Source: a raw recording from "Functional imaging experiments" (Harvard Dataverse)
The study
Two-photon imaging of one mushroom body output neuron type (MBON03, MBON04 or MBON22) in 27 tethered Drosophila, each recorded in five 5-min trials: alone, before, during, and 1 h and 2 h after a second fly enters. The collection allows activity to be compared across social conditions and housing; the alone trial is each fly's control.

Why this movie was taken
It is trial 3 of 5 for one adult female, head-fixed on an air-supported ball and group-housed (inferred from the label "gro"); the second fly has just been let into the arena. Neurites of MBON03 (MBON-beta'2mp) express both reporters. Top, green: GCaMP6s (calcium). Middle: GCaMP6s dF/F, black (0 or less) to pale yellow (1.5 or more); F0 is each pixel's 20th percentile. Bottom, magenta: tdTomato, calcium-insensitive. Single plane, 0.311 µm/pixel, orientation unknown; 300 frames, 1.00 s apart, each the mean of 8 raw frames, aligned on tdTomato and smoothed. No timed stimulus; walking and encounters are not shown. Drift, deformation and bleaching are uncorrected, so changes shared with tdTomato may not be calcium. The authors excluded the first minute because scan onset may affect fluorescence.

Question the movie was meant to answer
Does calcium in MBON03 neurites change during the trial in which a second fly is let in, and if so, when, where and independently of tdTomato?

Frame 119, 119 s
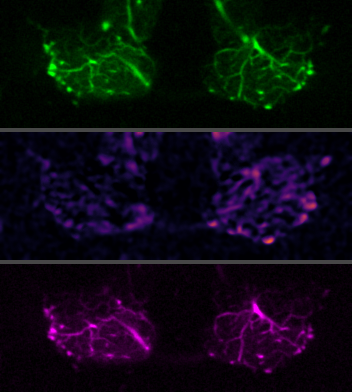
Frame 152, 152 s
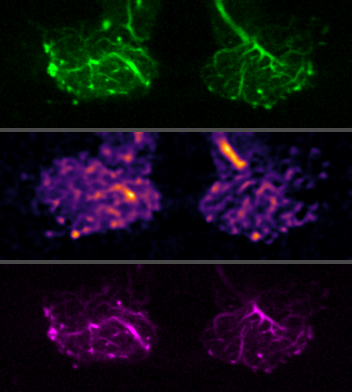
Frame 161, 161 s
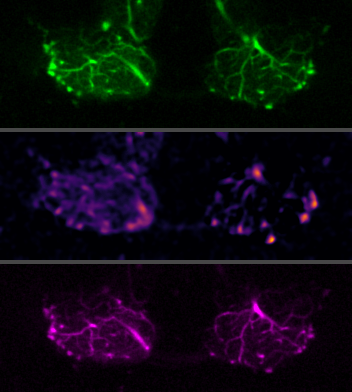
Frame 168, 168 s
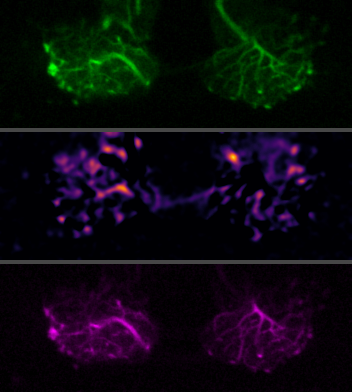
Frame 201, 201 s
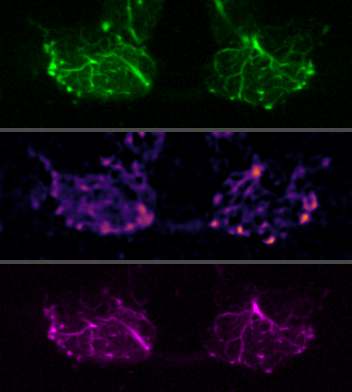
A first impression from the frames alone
The two MBON03 arbors are active separately, and the leading side reverses. Seen: at 137 s the partner mesh and its neurite are filled while the oblique-trunk mesh is nearly dark. At 161 to 163 s the oblique-trunk mesh is filled while the partner shows only patches that are also raised in tdTomato. tdTomato branches look similar at both times. Established: Kenyon cell input is local to each hemisphere, whereas many shared states (arousal, walking) would be expected to act on both sides. Inference: each arbor may receive partly independent drive or inhibition, for example from one-sided odour or touch by a neighbour, or from dopamine released on one side. The reversal argues against one fixed tilt, but a tilt that changes sign remains possible.

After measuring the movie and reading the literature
Left and right memory-output neurons partly diverge
In one fly, matching mushroom-body output arbors on the two sides of the brain mostly brighten together, but one is at times brighter than the other for about ten seconds and the brighter side then changes; tissue movement explains part of this, and its cause is untested.

The decisive test, volumetric imaging of both arbors, cannot be run here, and the red-channel control removes about 40% of the effect; the claim is therefore limited.

MBON03 is a pair of neurons, one per hemisphere, each with an arbor in the mushroom body lobe opposite its cell body. The two meshes should thus report two cells. The first reader saw one lit without the other, then the reverse.

The inequality is in the pixels. The GCaMP/tdTomato ratio, relative to its low baseline, was 0.97 in the oblique-trunk arbor and 1.18 in its partner at frame 137, and 1.16 against 1.03 at 161. Six sustained imbalances, three each way, occur in this movie after the first minute, against none between two halves of one arbor. Halves correlate at 0.93-0.95, the two arbors at 0.70, with the step at the midline.

The wording was too strong. The arbors are mostly synchronous, the second episode began as a rise on both sides, and no side leads in time. tdTomato was not constant: the partner's branches lost 11% between the episodes, in a pattern that suggests a focus shift. With tdTomato intensity and texture removed, the two episodes keep opposite signs (-0.075 and +0.053), but the second falls below the detection threshold. Against motion as the whole cause, pixels whose tdTomato hardly changed still brightened in one arbor and dimmed in the other, and frames 134 and 161 have similar red images but opposite imbalance.

Incomplete coupling is present in all five trials of this fly, also after control. Reversal is less secure: raw runs of both signs occur in three of the four other trials, controlled runs in one of four, and in the 1 h trial the controlled left-right difference is no larger than that between halves of the partner arbor. Imbalance is largest in this trial, but fluctuations as a whole rise too, and coupling was already incomplete before a second fly entered. A neighbour's one-sided smell or touch is thus not required. Turning, unequal decay and separate synaptic drive remain untested.

Averaging and smoothing could not create opposite changes, but a single plane and rigid alignment could leave motion between the arbors. The record reports nothing on sides, and no source paper was found. The nearest opened result shows larval output neurons keeping stimulus side. What is left as new is modest: partly independent ongoing activity in an adult MBON03 pair, in one fly, and a caution for work that treats hemispheres as independent samples.

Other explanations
1. Focal or tilt motion differing between arbors. For: green-red imbalance r 0.66; branch-shaped R dimming; about 40% loss on control; controlled detection loses the 153-164 run and all runs in 1 h and 2 h. Against: cross-validated texture R2 -0.47 for L-R in the main movie; mean imbalance change unrelated to plane similarity, r -0.015; tdTomato-stable pixels still show opposite green changes; local-shift correlations only 0.04 and 0.15. As main cause 0.3. Decisive test, volumetric imaging, cannot be run.
2. Shared drive, different gain, decay or adaptation. Against fixed gain: gain-matched L-R SD 0.065 vs half-arbor noise 0.012-0.017 without tdTomato control, and the sign reverses. For different decay: at 152 both sides rose and R fell sooner. 0.15-0.2 as account of the 153-164 event.
3. One-sided social odour or touch. For: L-R SD larger during (0.062 raw, 0.049 controlled) than alone and before (0.041-0.048; 0.036-0.038). Against: overall fluctuations rise too; controlled SD is back to 0.036-0.038 at 1 h and 2 h with the fly still present; incomplete coupling precedes the second fly. 0.08.
4. One-sided turning or dopamine signal. Untested. DANs are described as innervating lobes bilaterally; left-right differences with turning exist in other neurons.
5. Display artefact of per-pixel dF/F: rejected; seen in ratios from the green and magenta panels.
6. Averaging, smoothing or rigid alignment. Eight-frame averaging and smoothing cannot by themselves make one arbor rise and the other fall. A single global alignment and single plane leave relative motion of the arbors, which is rival 1.

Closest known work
- PMC13537232 (opened; preprint PMC12889419 not opened), NEAREST: larval MBONs. Same: some MBON types carry side-specific calcium, others symmetric; one-sided activation biases turning. Differs: larva, other types, imposed one-sided odour, cells of a pair not optically separated. Left as new: ongoing activity of an optically separable adult MBON03 pair with a reversing imbalance, in one fly.
- PMC10168698 (passages opened), adult whole-brain imaging: mirror-image components tested for turning differences (LAL, posterior slope, PPM2). Passages read do not report MBON03.
- PMC4416108 (passages opened): adult M4/6 cells including MBON-beta'2mp, each hemisphere treated as an independent n; no left-right comparison in passages read.
- PMC4273437 (passages opened): anatomy only.
- PMC6629933 (abstract only): lateral horn bilateral odour contrast; different neurons.

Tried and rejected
- Display effect and pixel noise as sole causes: rejected.
- Smooth left-right gradient: not supported.
- tdTomato texture as sole cause: not supported in the main movie, but it contributes.
- Reversal as a robust repeat in the other trials: rejected after tdTomato control, 1 of 4.
- Neurites as independent confirmation: left neurite 0.49 with L mesh, 0.45 with R; right 0.35 and 0.40; inconclusive.
- Consistent lead by one side: peak lag 0 s.
- Could not be run: volumetric or non-rigid plane correction, behaviour alignment, other flies, bleed-through calibration.
- Frames about 265-270 of the alone trial (gross displacement) were excluded from the statistics.

